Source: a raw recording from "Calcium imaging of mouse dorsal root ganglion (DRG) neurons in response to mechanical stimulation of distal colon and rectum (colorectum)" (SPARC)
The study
The authors keep mouse dorsal root ganglia (DRG, T12 to S1) connected to the colorectum in warm Krebs solution, stimulate the colorectum mechanically and chemically, and image which sensory neurons respond and in which ganglia.

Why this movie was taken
It is one recording of many, made to catalogue responses ganglion by ganglion, and was not picked for its content. It shows an L2 ganglion (mouse 20200923, saline group) in widefield; VGLUT2 neurons express GCaMP6f (brighter when calcium rises). According to the file name, the stimulus is graded colorectal distension (15 to 60 mmHg); onset times are not recorded. Only a small share of a ganglion's neurons serve the colon. Left: fluorescence as deposited, reduced in size. Right: the same field aligned, each spot's rise over its baseline relative to its surroundings (black none, white 5%), lightly smoothed in space and time. The right panel hides field-wide changes; focus shifts, movement or debris can light it up, and rings or crescents there are probably dust. 175 frames, one in 7 of 1225, so brief events can be missed. No time stamps (complete recordings of this series last about 30 to 35 s); scale not recorded.

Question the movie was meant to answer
Do any neurons in this ganglion change their calcium signal during colorectal distension, and if so which, when and for how long?

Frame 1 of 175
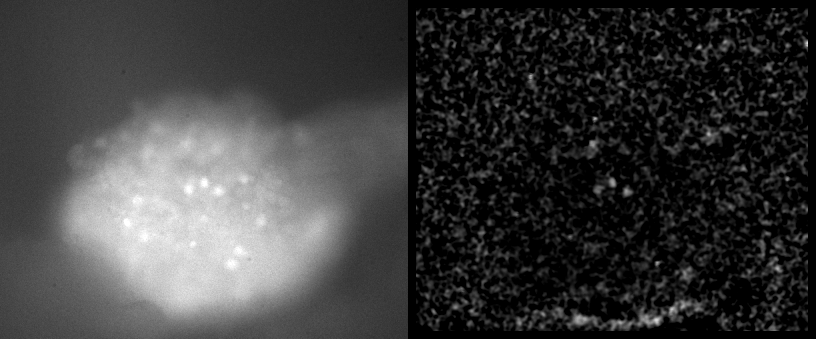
This L2 ganglion houses the cell bodies of pseudounipolar sensory neurons, each with a single axon that splits toward the periphery and the spinal cord. The few that serve the colorectum probably reach it through the lumbar splanchnic nerves. Distension stretches their endings in the gut wall, where mechanically gated channels depolarize the terminal. If spikes travel back and invade the soma, voltage-gated calcium channels open and GCaMP6f in the VGLUT2 neurons brightens, so the soma reports events that began centimetres away. GCaMP6f rises quickly and decays over hundreds of milliseconds, so sustained firing should build a plateau, whereas a single spike may pass unseen.

The ganglion now looks largely quiet. About a dozen small somata stand out from the diffuse glow of out-of-focus neurons and neuropil, and a nerve or root leaves on one side. High resting fluorescence could mean strong expression, raised resting calcium or stressed cells, and does not show firing. Three neighbouring central somata sit faintly above their baselines, which could be weak ongoing activity, but bright cells also show slight focus shift or early bleaching most readily. The patchy band along the ganglion's lower margin follows the tissue edge, so it is probably movement. No response can be assigned to distension yet.

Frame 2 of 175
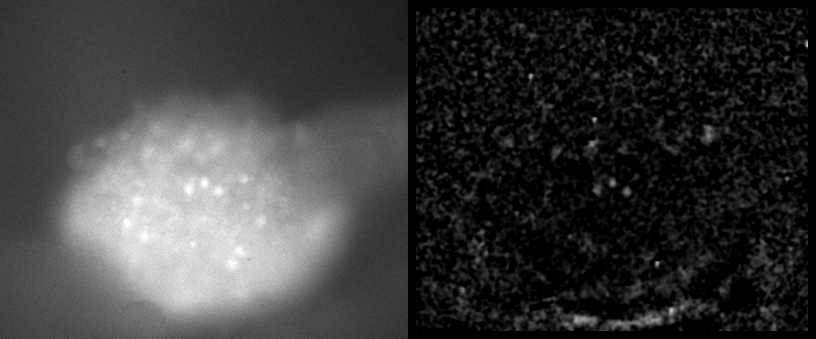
The ganglion stays essentially quiet over this step, which is about 0.2 s if the recording has the usual length for its series. The same three central somata remain slightly above baseline, none clearly climbing. GCaMP6f outlasts a short burst of spikes by longer than this, so their persistence cannot yet separate low ongoing firing from slow bleaching or focus drift. That all three hold similar levels together leans toward a shared optical cause, since independent neurons would be expected to diverge.

A faint patch near where the nerve joins the ganglion stands out better, and it coincides with a dim, blurred soma in the raw fluorescence. It was already present before, and the surrounding noise has fallen, so this is better contrast rather than a new calcium rise. It is a candidate neuron to follow. The lower-margin band persists along the tissue edge, still fitting movement. No distension response is evident.

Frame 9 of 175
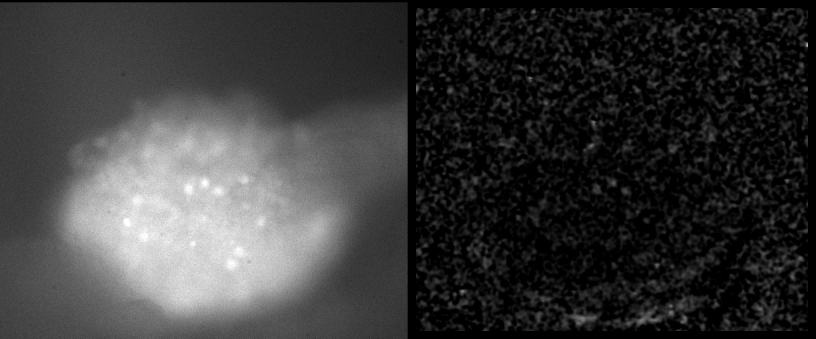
The ganglion makes a small, abrupt shift near the end of this interval, and no neuron answers it with a clear calcium rise. Over roughly 1.3 s, if the recording has the usual length, the tissue first holds still. It then moves within about 0.4 s by roughly a third of a bright soma's width against the fixed dark specks, and a thin blank strip opens along the border of the deposited image. A stretch of the gut could tug the ganglion this way through its nerve, but a single shift could equally be bath movement.

The three central somata fade together until they barely stand above the noise, and the candidate near the nerve junction, which had held through the first steps, fades almost completely. Somata clearing calcium after a burst that ended before the recording could decay over about a second. However, the band along the lower margin, where no discrete somata are resolved, weakens in the same steps as the shift. A change in position or focus would lower all of them at once, which strengthens the optical reading of the trio and makes the candidate less convincing.

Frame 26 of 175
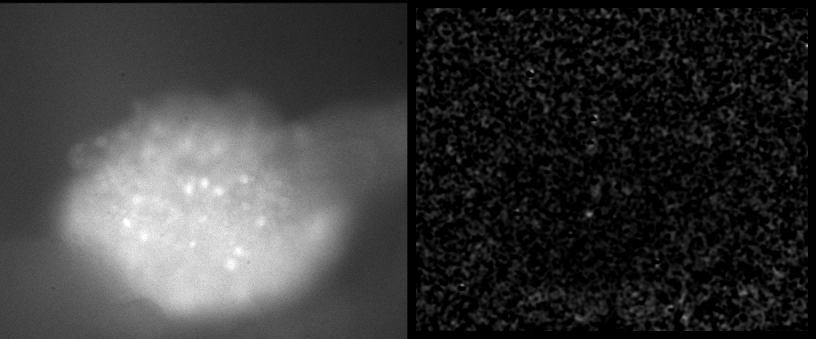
One small spot in the ganglion's interior, just below the central trio, now rises clearly above the background while the tissue holds its shifted position. It begins within a few tenths of a second of the shift, climbs over about 2.5 s and then holds at roughly 2%, assuming the usual recording length. If it is a neuron, the gradual climb fits low-rate firing that loads calcium faster than the soma clears it; a single spike would rise quickly and then decay. A low-threshold stretch afferent could begin this way early in a distension step.

The identification is weak, because the spot is narrower than the bright somata and lies on a dim structure rather than an obvious cell body. It might be a small dim cell, a process, or a particle on the tissue. Unlike the dust-like points elsewhere, it has no dark speck beneath it and no paired crescent.

The lower-margin band stays faint and the nerve-junction candidate does not recover, as expected if both depended on the earlier tissue position. A fall when the tissue returns, or a second rise at another shift, would be informative.

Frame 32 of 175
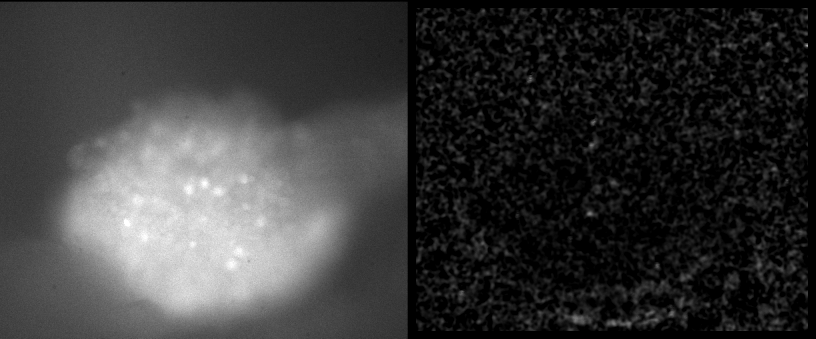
The ganglion springs back towards its starting position in the last two steps, while its one faint candidate stays up. Over roughly 1.2 s, assuming the usual recording length, the spot below the central trio holds near 1.7%. Steady low-rate firing could hold a small cell there, with calcium entry balancing clearance, though no distinct soma is visible beneath it. Because it has not yet dropped while the tissue moves, a purely position-dependent contrast is less likely than before; smoothing in time could hide a short lag.

At the end of the interval the blank strip at the image border shrinks and the lower-margin band strengthens into streaks along the tissue edge, as several dust-like points change together. Neurons firing independently would not trace that margin, and bleaching would not reverse, so the band marks the ganglion's original position. The shift lasted about 4.4 s. A held pull of that length would suit a distension step, but one episode cannot exclude bath movement. The bright somata show no convincing response.

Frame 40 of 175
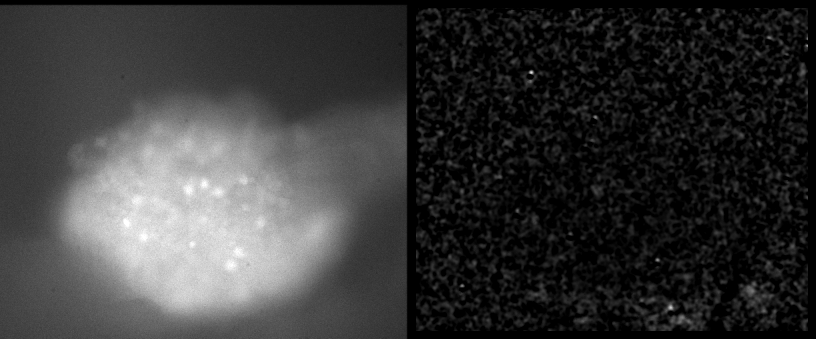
The ganglion rests briefly at its original position and then shifts again, further than before, while its bright neurons stay quiet. For most of this roughly 1.5 s interval, assuming the usual recording length, the tissue lies still and the lower-margin band is back; the central trio also glimmers faintly again, which ties both to position rather than firing. In the final step the tissue jumps by more than half a bright soma's width, nearly twice the first shift, and separate patches appear farther along the edge. The points that sharpen near the lower pair of bright somata and above the ganglion lie on fixed dark specks, so neither needs a calcium source.

The spot below the central trio stays up for a few tenths of a second after the tissue has returned, then falls by more than half. A small cell clearing calcium after firing stops would lag like this, so it remains a weak candidate.

The patches near the edge resolve no soma and probably reflect displacement. Distension pulling harder on the nerve would give a larger second shift, but two events are too few to decide.

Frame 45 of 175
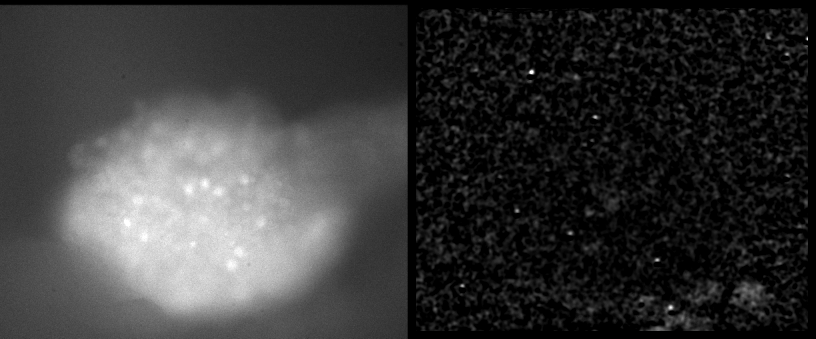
The ganglion stays shifted and shows no clear neuronal response, but two faint interior changes are worth following. Over this roughly 1 s interval, assuming the usual recording length, the small spot below the central trio climbs back to about 1.4%, starting a few tenths of a second after the shift. A weakly driven neuron responding again to stretch could do this, and it still has no dark speck beneath it. It returns no stronger than before although the shift is larger, which is not what a cell grading its firing with stretch would show.

In the last two steps a broader, diffuse patch also begins to emerge between that spot and the trio. It could be a deeper, out-of-focus neuron beginning to load calcium, but it barely exceeds the noise. A soma that is firing repeatedly should keep rising or hold a plateau, whereas a fluctuation should vanish.

The patches beyond the lower margin reach their level within a step or two and persist. They lie at or just outside the ganglion's edge, where no somata are resolved, so a sustained shift in tissue or focus explains them better than firing. The bright somata remain near baseline.

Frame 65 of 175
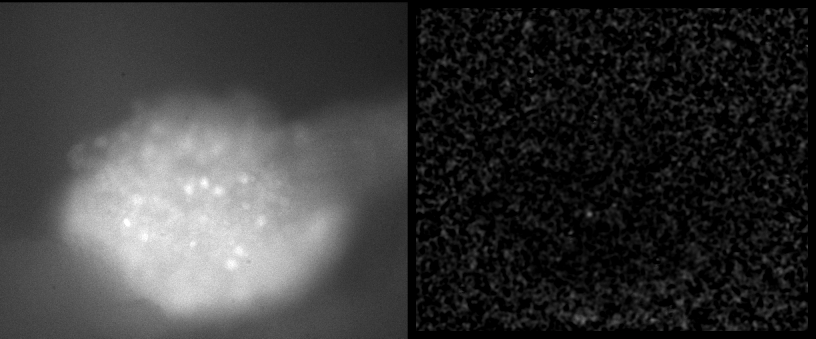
The ganglion's bright neurons remain quiet while the tissue springs back a second time. For most of this roughly 3.5 s interval, assuming the usual recording length, the patches beyond the lower margin hold their level. In the last step they collapse together with nearly all the dust-like points. Somata clearing calcium would decay individually and could not erase signals outside the ganglion, so the tissue has returned close to its earlier position. This pull lasted about 4.6 s, much like the first, so a stimulus of fixed length is becoming more likely than random bath movement.

The diffuse patch near the central trio faded within about half a second, so I drop it as a deeper firing neuron. The small spot below the trio behaves differently: it fades, flickers and rises again while the tissue is held still, climbing once more just before the return. Its place among the cells does not change although the dust slips past by several times its possible drift, so it rides on the tissue and is not dust on the optics. A small cell with irregular low-rate firing is possible, as is a loose particle on the surface. It does not follow the pull closely.

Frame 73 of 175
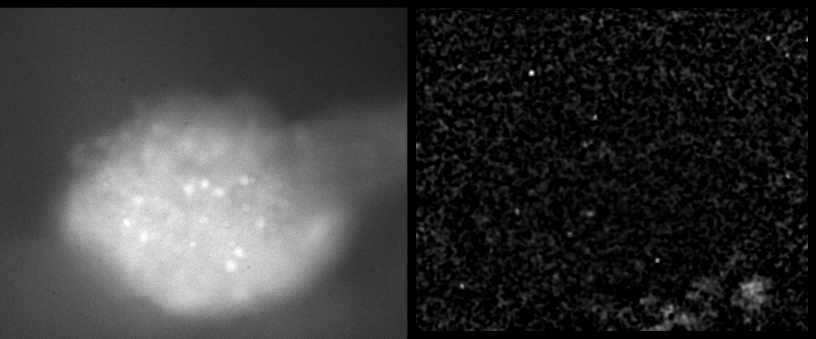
The ganglion shifts a third time while its bright neurons stay quiet. Over roughly 1.5 s, assuming the usual recording length, the lower-margin band returns for just over a second. In the final step, patches appear abruptly just outside the ganglion's lower edge, and the dust-like points sharpen. The dark specks jump together relative to the somata and a wider blank strip opens along one border, suggesting the deposited movie was already shifted to follow the tissue.

The three shifts began about 6 s apart, and the two completed ones were each held for about 4.5 s. Each has carried the tissue further from its starting place than the last: a third, then over a half, now about three quarters or more of a bright soma's width. Regular, growing pulls suit graded distension acting through the nerve better than bath flow or drift, though no pressure record confirms it.

The small spot below the central trio flickers between steps without building a plateau. The bright somata show no detectable rise at the jump, so if this is a stronger stretch of the gut, no resolved neuron has answered it yet.

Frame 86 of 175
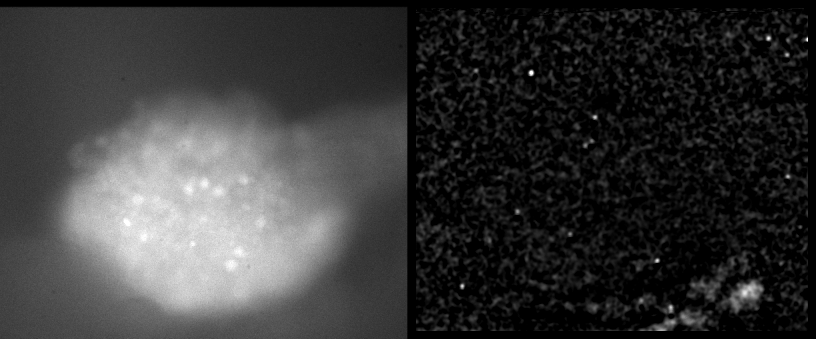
The ganglion stays displaced, and its resolved neurons show small opposite changes rather than a calcium response. Over roughly 2.4 s, assuming the usual recording length, the patches outside its lower edge persist, and the outermost becomes somewhat brighter and more compact before levelling off. Slowly adapting distension afferents could produce a similar plateau by firing throughout a stretch. However, this patch lies beyond the ganglion's border where no soma is resolved, and the dust-like points stay sharp with it, so a held shift in tissue or focus remains the better explanation.

Inside the ganglion, the lower of the paired bright somata sits about 0.9% above its baseline, while the central trio has dimmed by about 1% relative to its surroundings. Firing could brighten one cell but would not dim three others together; a slight tilt or change of focus would do both.

The small spot below the trio flickers for under a second and then sinks to about half a percent, although the pull is now larger than before. That argues against a graded stretch response in it. No neuron shows a convincing sustained response.

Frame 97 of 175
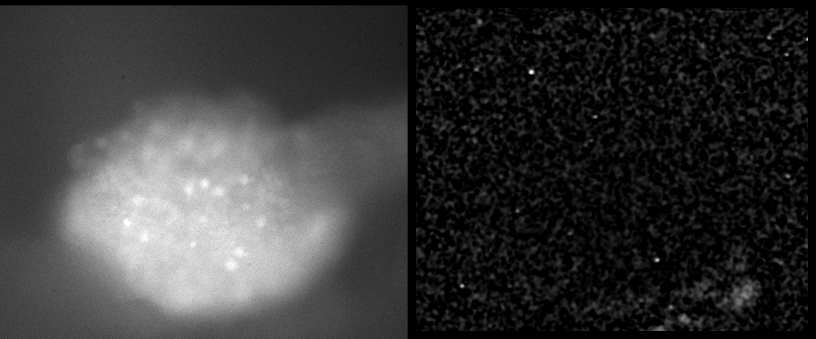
The displaced ganglion holds and then begins to settle back, and one resolved soma keeps a faint glow until it does. For most of this roughly 2 s interval, assuming the usual recording length, the patches at and beyond the lower margin hold. In the last step they dim together with the dust-like points without vanishing. Neurons ending a shared discharge could not dim specks, so a partial return of the tissue or focus fits better, as in the earlier episodes.

The lower of the paired bright somata carries a weak, round, soma-sized glow of about 0.8 to 1.1%, clearest midway and lasting until the tissue starts to move. A slowly adapting stretch afferent firing at low rate could hold such a level, and unlike the edge patches this lies on a visible cell. However, it weakens in the very step in which the tissue begins to return, and its upper partner and another soma in the lower half sit slightly high as well. A small change of focus over this part of the ganglion would lift all of them. The central trio stays dimmed meanwhile, so the ganglion shows no common or sustained distension response.

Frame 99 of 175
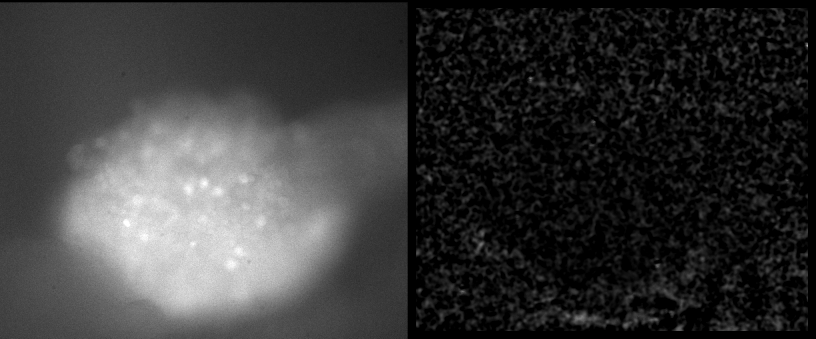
The ganglion's neurons stay quiet while the tissue completes its third return. Within the first step, about 0.2 s if the recording has the usual length, the long-lived patches beyond the lower margin disappear into the noise, and the dust-like points fade and break into faint pairs as the whole raw field jumps. A soma clearing the calcium of several seconds' firing would leave a tail over hundreds of milliseconds, so this abrupt loss further supports displacement over a neuronal plateau.

Weak signal then appears along the ganglion's own outline, at its nerve-free end and as a strengthening band beneath its lower edge. Spread along a border with no resolved somata, it marks the resting position, as in the earlier rests.

The glow over the lower of the paired bright somata sinks into the noise in the same two steps as the tissue returns, so a cause in focus or position is likelier than firing. Release of a distension step could move the ganglion this way, but no neuron keeps a calcium signal through it.

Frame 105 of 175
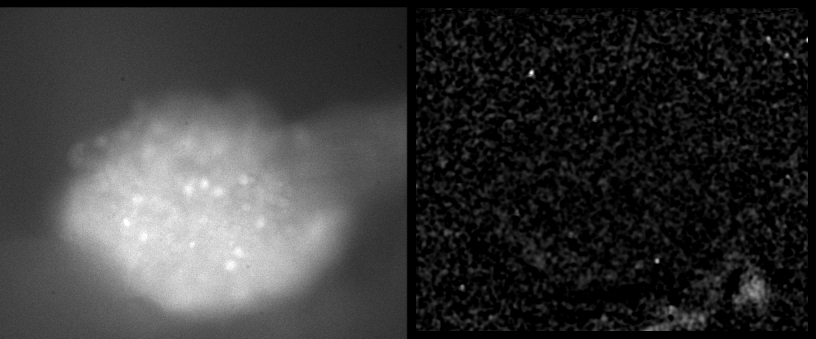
The ganglion shifts a fourth time while its bright neurons give no convincing response. Over roughly 1.1 s, assuming the usual recording length, the band along the lower margin holds, then fades before patches appear abruptly outside the edge and the dust-like points sharpen. A blank strip again opens along the border of the deposited image, so the outermost patch, bright but with no soma resolved beneath it, is better read as displacement than as a neuron firing.

The four shifts began about 6 s apart, the first three were held for roughly 4.4 to 4.6 s, and each of these carried the tissue further than the last. In a closely related mouse preparation, a computer-controlled valve steps the colorectum through 15, 30, 45 and 60 mmHg for 5 s each (PMC6513768). Four regular pulls of growing size fit that protocol far better than random drift, rhythmic contraction or a steady pump, so these are probably the distension steps reaching the ganglion through its nerve, although pressure was not logged here.

The lower of the paired bright somata brightens again as the tissue moves, by under 1%. Its rise keeps step with the displacement, so it cannot yet be called a stretch response.

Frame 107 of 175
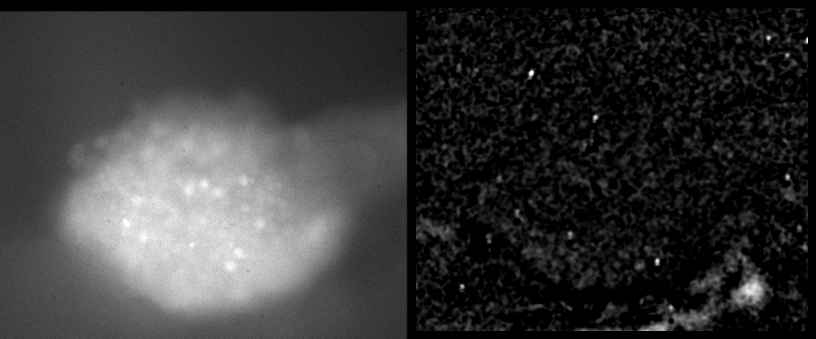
The ganglion completes its fourth and largest shift, and its neurons still do not report a stretch convincingly. In about 0.4 s, assuming the usual recording length, the tissue reaches a little over one bright soma's width from its starting place. The patch beyond the lower margin brightens and becomes more compact, mostly in the first step, then nearly levels off. A firing soma could load calcium on this timescale, but the blank strip along the image border widens in that same step and then stops, and the dust-like points sharpen with it. Intensity that follows position this closely points to displacement.

A faint haze also appears inside the lower margin, with a dark band between it and the outer patches. Many deep neurons firing weakly together could produce a diffuse glow, but a bright and dark pairing along the border better fits an edge that has moved or changed focus.

The lower of the paired bright somata is now about 1.3% above baseline while the central trio dims further against its surroundings. Opposite changes in neighbouring parts of the ganglion suit a tilt of the tissue through the focal plane, so no distension response can be assigned.

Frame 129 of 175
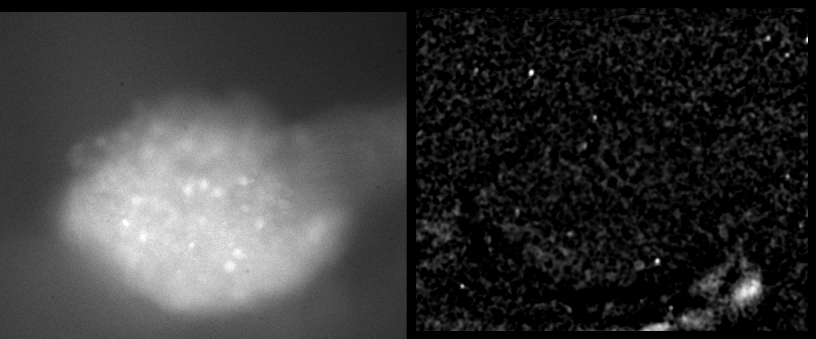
The ganglion holds its largest shift, and one resolved neuron, the lower of the paired bright somata, shows its strongest glow so far. Over roughly 4 s, assuming the usual recording length, its faint round signal strengthens to about 1.7%, holds, then weakens slightly towards the end. A slowly adapting stretch afferent firing at low rate could hold this level, and the same soma glowed during the previous displacement, so a response growing with stretch is worth considering.

Its company argues otherwise. Its upper partner and another soma in the lower half also rise, by about 0.8%, and fine contrast across the lower half of the ganglion increases. The central trio and the somata beyond it dim by up to 2% against their surroundings, and contrast falls there. Few colonic afferents are expected in one ganglion, so many cells changing in two opposite regional groups fit a tilt or focus change better than firing. The patches outside the lower margin hold throughout, and several dust-like points and the inner haze weaken as the glow does. If the glow is neuronal, it should outlast the next abrupt return by hundreds of milliseconds.

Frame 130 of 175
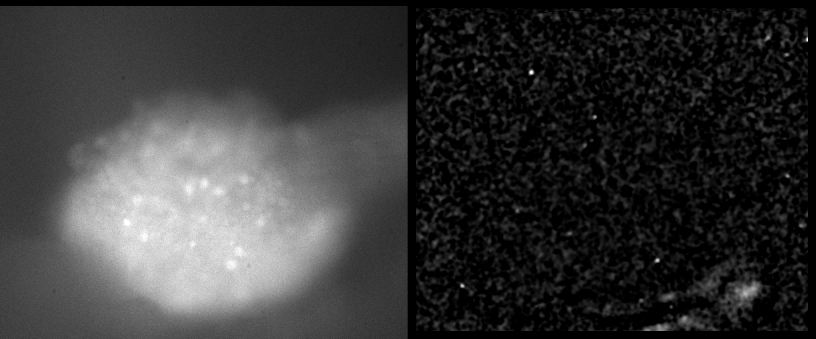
The ganglion starts its fourth return, and the best candidate among the bright neurons fails the test set for it. Within about 0.2 s, assuming the usual recording length, the glow over the lower of the paired bright somata falls by about half. At the same moment the raw field jumps, the blank strip along its border narrows by about half, and the patches outside the lower margin dim sharply without vanishing. After seconds of firing, a soma should clear its calcium over hundreds of milliseconds, so a loss that matches the tissue's movement favours a focus or position effect. The test is not decisive, because the glow was only a percent or two and already weakening, and a short tail could hide in the noise.

A faint streak emerges along the lower edge, where no soma is resolved, again fitting a moving border. This displacement lasted about 4.6 s, like the three before it. Four pulls of equal length and growing size strengthen the case for graded distension acting through the nerve, without a pressure record to prove it. No other bright soma rises as the tissue returns.

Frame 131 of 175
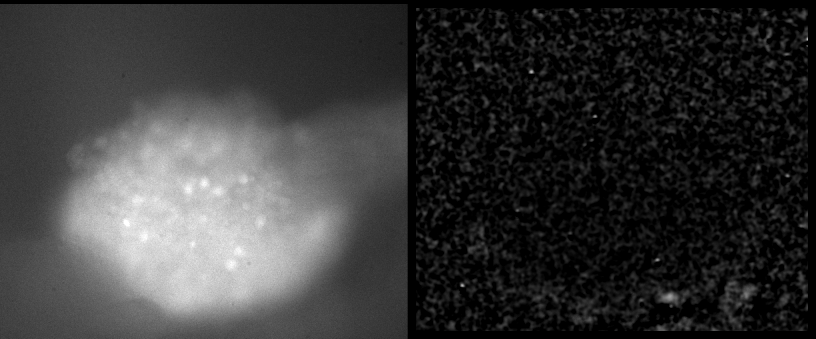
The ganglion continues its fourth return, and no neuron keeps a calcium signal through it. Over about 0.2 s, assuming the usual recording length, the patch outside the lower margin dims further, the dust-like points weaken, and the blank strip along the image border narrows again. The lower of the paired bright somata falls to the noise, in step with the tissue, which adds to the case that its glow was optical, though so weak a signal could decay unseen.

One spot goes the other way: the streak on the lower edge brightens into a compact patch. A neuron firing as the pull is released could do this, but no soma is resolved there, and the patch rises as its outer neighbour falls, as expected of an edge sliding to a new position. A faint glow at the nerve-free end also recurs, as in the third return. The ganglion therefore seems to retrace a similar path, as it should if the same kind of pull is released each time.

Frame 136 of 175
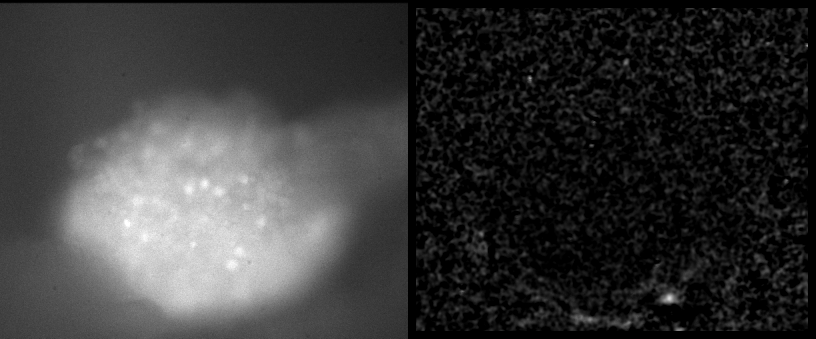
The ganglion finishes its fourth return and settles, while one compact patch on its lower edge stays lit. Over roughly 1 s, assuming the usual recording length, the patch brightens mainly in the first step or two and then levels off. A neuron discharging as the pull is released could build such a plateau, and it has now held for longer than a single spike would allow.

A changed surface explains it better. No soma is resolved at that spot. In the earlier rests a small dark smudge, distinct from the round fixed speck beside it, lay over the tissue here; now the smudge is gone and the tissue simply shows its own fluorescence. Something on the ganglion's surface has probably been carried off by the largest shift. The outer patch fades towards the noise over the same steps, the dust-like points dim or split into faint pairs, and a weak band spreads along the lower margin while the nerve-free end stays faintly lit, much as after the third return. The resolved bright somata, including the earlier candidate, remain near baseline, so no distension response can be assigned.

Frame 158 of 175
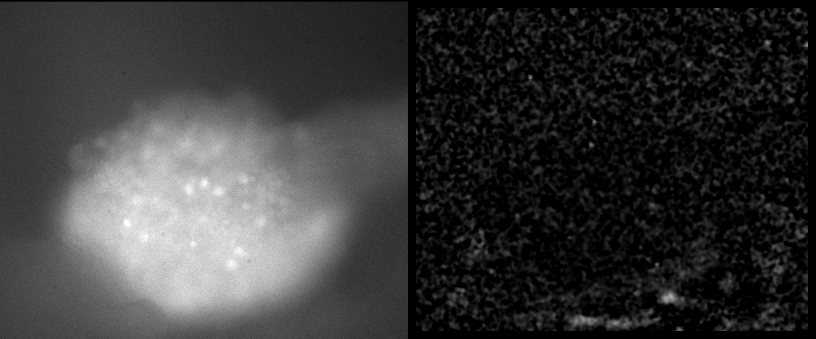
The ganglion stays settled for roughly 4 s, assuming the usual recording length, and no resolved neuron shows a calcium rise. The compact patch on the lower edge holds almost level, losing less than a tenth of its strength. Neither an adapting afferent nor a soma clearing calcium after a burst would be expected to stay so constant, and the patch still overlies no distinct soma. A lasting change in what covers the tissue therefore remains the better explanation. The band along the neighbouring margin slightly strengthens, as it does when the ganglion lies at rest.

No fifth shift occurs, although at the earlier spacing of about 6 s one was due near the start of this interval. A steady pump or rhythmic contraction would be expected to continue, whereas a series of four graded distension steps would end here, so the stop supports distension as the source of the pulls. If so, neither the largest step nor the recovery after it leaves a lasting discharge in the resolved somata.

